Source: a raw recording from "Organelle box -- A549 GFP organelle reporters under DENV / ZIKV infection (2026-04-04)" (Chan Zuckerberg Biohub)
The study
Live A549 human lung adenocarcinoma cells, each well carrying one GFP-tagged organelle marker, were imaged in 3D every 6 h on a spinning-disk confocal, either uninfected or infected with Dengue or Zika virus. For this marker there is one well per condition.

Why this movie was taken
It is one of 8 uninfected control fields (well A4), for comparison with 9 Dengue (A5) and 9 Zika (A6) fields; nobody chose it for what it shows. Left: GFP-tagged PNPLA2, a lipid droplet marker, as a maximum projection that may not span the cells' whole depth, reduced in size, gamma 0.7, fixed contrast; the brightest parts can saturate. Right: the same field in label-free phase, one plane. Virtual-stain channels are not shown. There are 5 frames, at 0, 6, 12, 18 and 24 h after the first; 0.352 µm per pixel. No virus was added here; the archive says filming began a few hours after virus was added to the infected wells. Cells can move, divide or detach unseen between frames. No correction for bleaching, drift or focus was added. Fields of one well may overlap and are not independent replicates.

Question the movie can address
Without virus, what happens to the PNPLA2 signal and to the cells over 24 h, if anything?

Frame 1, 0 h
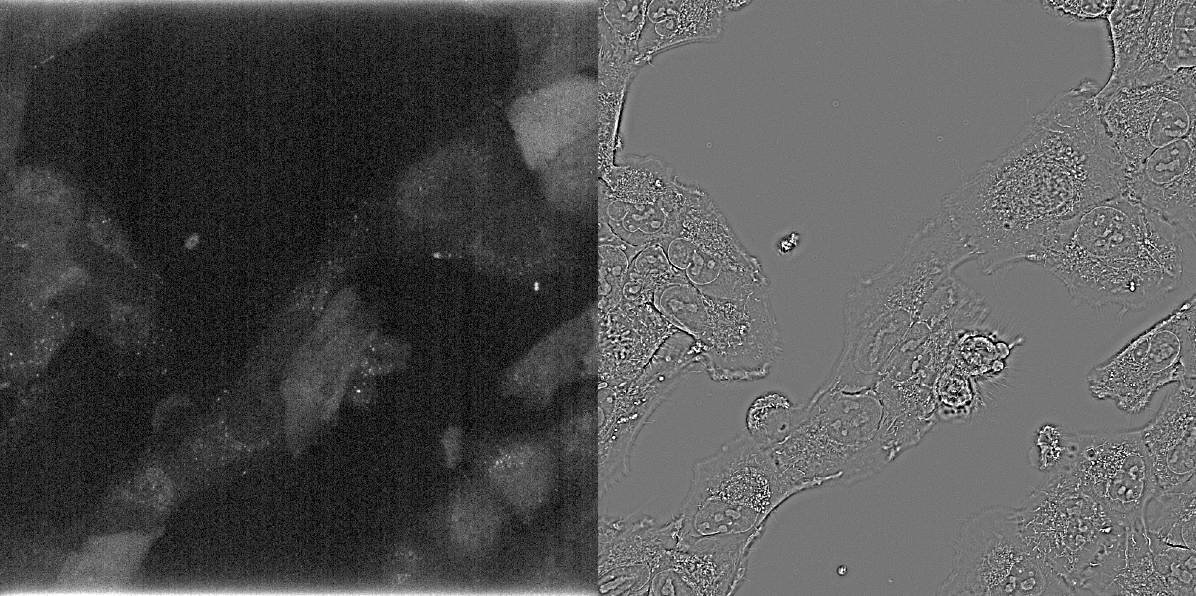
PNPLA2, also called ATGL, is the lipase that takes the first fatty acid off stored triglyceride. In other cells it moves between cytosol, ER and lipid droplet surfaces, is activated by CGI-58 and restrained by G0S2 and by perilipins that limit its access, and frees fatty acids for mitochondria and signalling. The GFP tag therefore shows where the lipase is, not how much fat is stored or how fast it is being broken down. Flaviviruses are known to alter droplet turnover [PMC8175637], so this virus-free well shows how far marker and cells drift by themselves.

At the start most of the lipase appears diffuse through the cells. Bright puncta, about 28 per 10,000 µm² of cell area and spread over the islands, are probably droplet-bound enzyme. Phase shows far more cytoplasmic granules than there are puncta, so most granules lack detectable PNPLA2. Neighbouring cells differ severalfold in haze, suggesting uneven expression of the tagged protein, although cell thickness also adds to a projection.

The A549 cells form spread, subconfluent islands with clear nuclei and nucleoli, leaving open substrate, over 40% of the field, to grow into. Two rough, folded crescents at free edges carry diffuse PNPLA2 haze and one caps a thin lamella, so they are probably membrane ruffles of motile cells. A touching pair of rounded bodies on the central strand, each 12 to 16 µm across, trails fine retraction fibres and one bears blebs. They may be daughters finishing division, or dying cells; several PNPLA2 puncta lie inside them.

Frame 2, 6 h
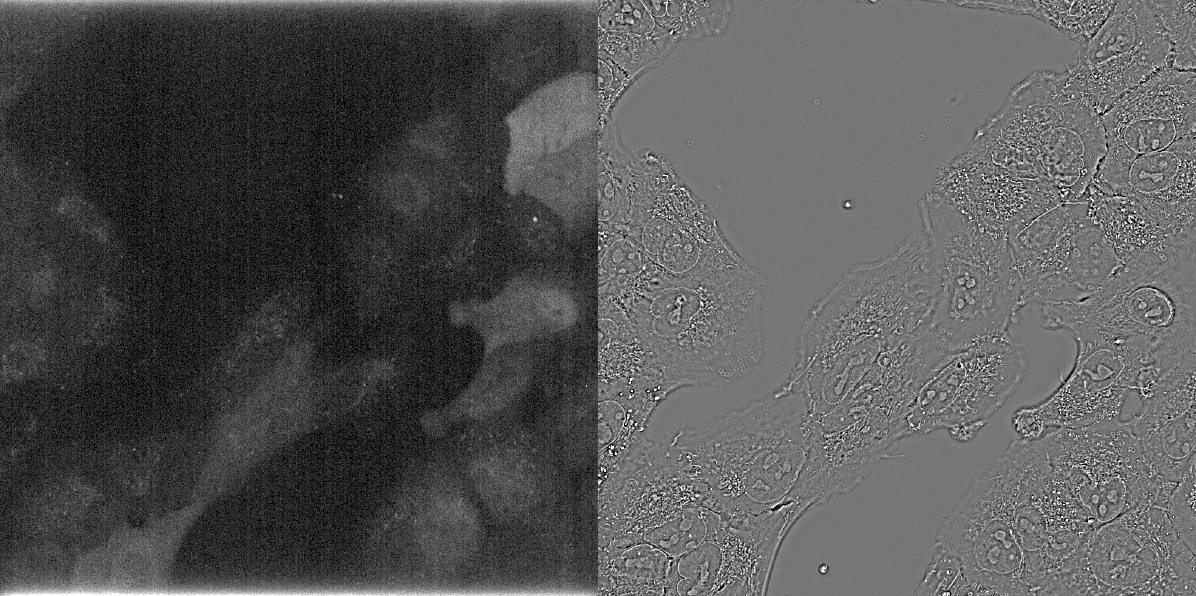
The A549 cells are spreading and joining up, and PNPLA2 loses many of its puncta while its haze holds. Bright puncta fall from about 28 to 8 per 10,000 µm² of cell area, and in total number too, across the field, whereas typical cell haze is unchanged. The lipase may be leaving droplets, or small droplets may have been consumed as cells settle; a shift in the imaged depth could contribute, so this does not measure lipolysis.

The central cells extend broad, thin lamellae onto open substrate, the left island now meets the strand at the base of the gap between them, and cells on the right bridge a gap that separated them from the upper island. Smoothly curved free edges there and below suggest actomyosin tension between adhesions, probably balancing actin-driven protrusion.

Two neighbouring hazy cells sit at that bridge, the upper clearly brighter. A hazy cell and a brighter neighbour at the field's margin stood there before, so migration into view explains them at least as well as division. Where the rounded pair lay on the central strand there is now a flat cell with a nucleus, nucleoli and a small ruffled protrusion, which favours daughters that respread, though detachment of the pair is not excluded.

Expression differences persist, with the brightest cells still at the upper right.

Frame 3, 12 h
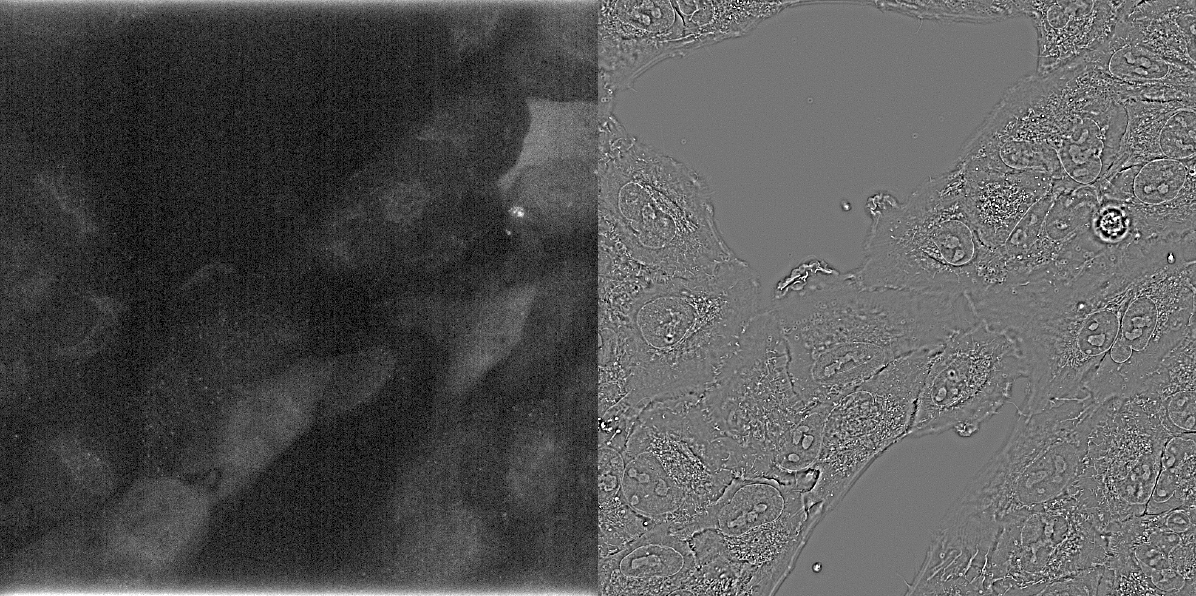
The A549 islands are fusing into a more continuous sheet, while PNPLA2 remains mainly diffuse. The left island and central strand, already joined at the base of the gap between them, have now closed it for roughly another 50 µm, and cells have filled the notch below the right-hand bridge, narrowing the open substrate. Protrusion followed by new cell-cell contacts probably drives this. A rough, folded crescent along the leading edge holds faint PNPLA2 haze, so it is probably a ruffle of a living cell.

A compact, vesicle-filled body about 10 µm across, ringed by a halo, now sits among the right-hand cells, with a cluster of bright PNPLA2-channel puncta at its margin. It looks like a dying cell or remnant, so concentrated tagged protein or autofluorescence is as plausible as droplet-bound lipase. A single punctum lay nearby at 6 h, but its link is uncertain.

At the bridge, two nuclei now abut, one in an elongated hazy cell and the other in a dimmer neighbour; whether these are the two cells seen earlier remains unresolved. The upper-right cells look slightly dimmer; spreading, lower expression or bleaching could explain that, but typical haze elsewhere barely changes. Bright puncta stay scarce, about 5 per 10,000 µm², so the early loss has not reversed and no general recruitment to droplets is visible.

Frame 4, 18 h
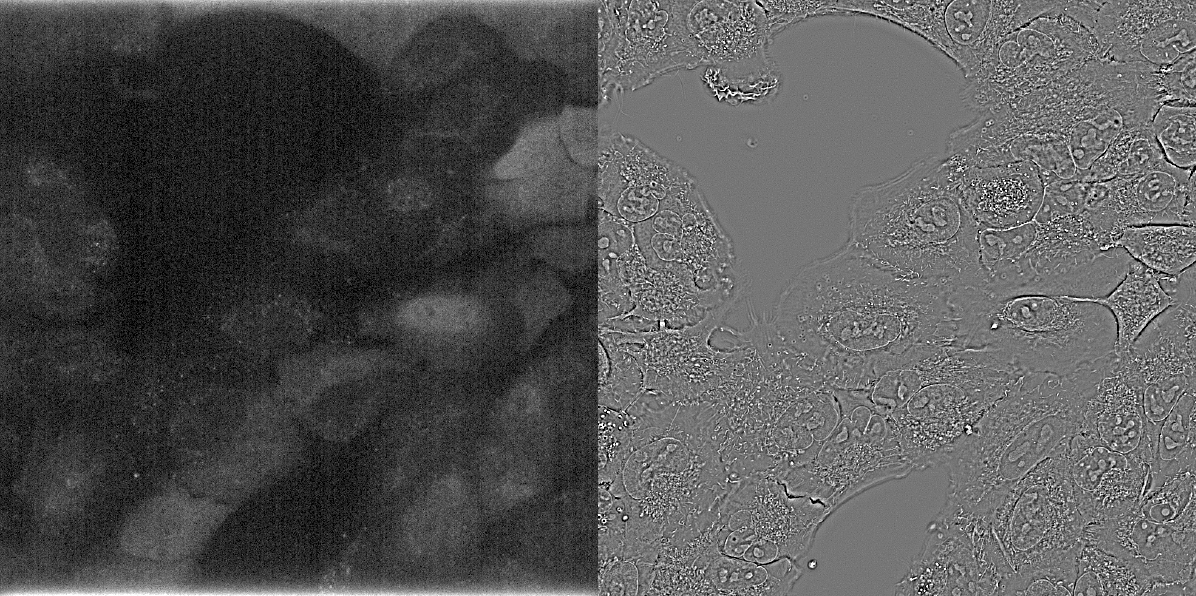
The A549 sheet keeps closing, but contacts are reversible. Cells advance from the right and below to shrink both open spaces, yet the left island has pulled into a smoother, more compact outline. It has parted at the field's margin from the cells above it, leaving thin retraction fibres, and the upper end of its seam with the central strand has reopened by roughly 15 to 20 µm; deeper in, the two remain joined.

Near the bridge, the brightest hazy cell now has a thick oval body over its nucleus, apparently with a thin, dimmer lamella beside it, and a taut edge links it to an angular, contracted neighbour. Retraction between adhesions is likely; a recent division is possible, but none was seen here. Its brighter PNPLA2 haze could simply reflect greater thickness. The haze spans the nuclear region and spares a small, probably nucleolar, spot.

The vesicle-filled body and its puncta are gone, favouring a detached remnant. The earlier edge crescent has flattened away, while a new one about 30 µm wide borders a lamella of the upper island and carries faint PNPLA2 haze, as expected of transient membrane ruffles.

A few cells show faint puncta in granule-rich perinuclear areas, possibly droplet-bound lipase, but bright puncta stay scarce and PNPLA2 mostly diffuse. The upper-right cells are about as bright as at 12 h, arguing against fast, continuing bleaching.

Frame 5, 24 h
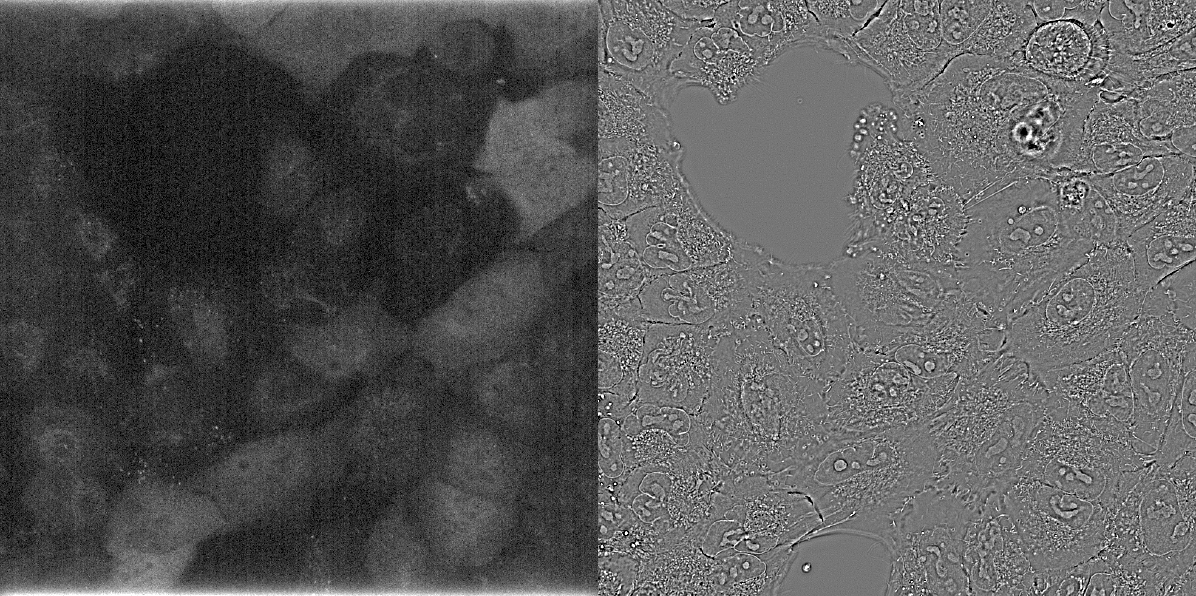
The A549 cells have nearly completed a continuous sheet and at least one is probably dividing. Near the upper right, a cell about 20 to 23 µm across has rounded up and left retraction fibres in the cleared rim around it. A central band visible in phase coincides with a 3 to 4 µm stripe where the PNPLA2 haze drops, as expected if a metaphase plate excludes diffuse protein. Rounding with retraction fibres is typical of mitotic entry [PMC9106588], though no DNA label confirms it.

The left island has rejoined the cells above it and closed its seam with the central strand, enclosing the upper space, and cells have reduced the lower one to a small pocket; only about 9% of the field stays open. Migration and spreading probably drive this, with division adding cells.

The hazy oval and its taut neighbour are gone. A broad, flat cell with somewhat dimmer PNPLA2 haze over about twice the area now lies there, consistent with respreading and with thickness having contributed to the earlier brightness, although its identity is uncertain.

Also at the upper right, a vesicle-filled body again matches a PNPLA2-channel cluster, whereas a larger refractile body nearby lacks comparable signal; both may be dying-cell remnants. Two adjoining granule-rich cells beside the upper space have blebs at the edge, possibly stress or respreading after division, without strong lipase recruitment.

Scattered puncta persist, mostly on the left, but PNPLA2 remains largely diffuse. Bright puncta, about 8 per 10,000 µm², have not returned to their starting density; lipolysis itself remains unmeasured.

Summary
PNPLA2 (ATGL) starts triglyceride breakdown. In other cells it exchanges between cytosol or ER and droplet surfaces, where CGI-58, G0S2 and perilipins control its activity. Here most tagged lipase stayed diffuse from 0 to 24 h, with persistent differences in haze between neighbouring cells. Bright puncta, about 28 per 10,000 µm² of cell area at 0 h, fell to 8 by 6 h and stayed at 5 to 8.

The cells rearranged strongly. Open substrate shrank from about 44% to 9% of the field. By 6 h central cells had extended broad lamellae, the right-hand gap was bridged and the left island met the central strand. Their seam lengthened by 12 h, partly reopened at 18 h, when the island also parted from the cells above it, and closed again by 24 h. Protrusion, contraction and new contacts probably drove closure, with transient ruffles at free edges. Division probably contributed: a rounded pair at 0 h gave way to a flat cell, and at 24 h a rounded cell with retraction fibres had a band excluding PNPLA2, as a metaphase plate would. A hazy oval at 18 h was replaced by a broader, dimmer cell at 24 h, consistent with respreading. Vesicle-filled bodies with PNPLA2-channel clusters appeared at 12 and 24 h, probably dying-cell remnants. Many cells kept clear nuclei and nucleoli throughout.

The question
Partly answered. Without added virus, the PNPLA2 signal is mainly diffuse in all five frames, but bright puncta become about three to six times sparser by 6 to 12 h and do not recover, although some scatter again on the left at 24 h. Three other fields of this uninfected well show a similar decline, as do one Dengue and one Zika field, so it needs no virus and is a baseline to allow for. Typical haze does not change, so bleaching is an unlikely main cause; the brightest upper-right cells lose roughly a fifth of their haze, which spreading, lower expression or modest bleaching could explain. Early droplet use, loss of lipase from droplets or a shift in imaged depth could each thin the puncta, and lipolysis is unmeasured. Phase clearly shows the sheet closing, with probable mitosis and occasional probable cell death. One well cannot establish normal variability or any infection effect.

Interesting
First, abundant cytoplasmic granules accompany few PNPLA2 puncta in every frame, and the granules remain as bright puncta thin out. They may be lipase-poor droplets or other organelles, such as lysosomes or lamellar bodies. I am confident of the mismatch, not of granule identity. A neutral-lipid dye with LysoTracker, plus oleate loading and full-depth stacks, would test this and whether droplets are consumed early.

Second, some granule-rich perinuclear areas carry textured PNPLA2 signal, including left-hand cells at 12 and 18 h. This could be ER- or droplet-associated lipase, or autofluorescence. Confidence is low to moderate. Untagged cells and ER and lipid co-labels at higher resolution would distinguish these; CGI-58 or G0S2 perturbation could test regulated recruitment.

Third, vesicle-filled bodies match PNPLA2-channel clusters at 12 and 24 h, while a larger refractile body nearby at 24 h lacks comparable signal. Dying cells may differ in expression, stage or retained lipid, or one may be autofluorescent. The association is fairly clear but rests on two bodies. Annexin V and caspase reporters, lipid dye, untagged controls and minute-scale imaging would test it, and a DNA label would confirm mitosis.

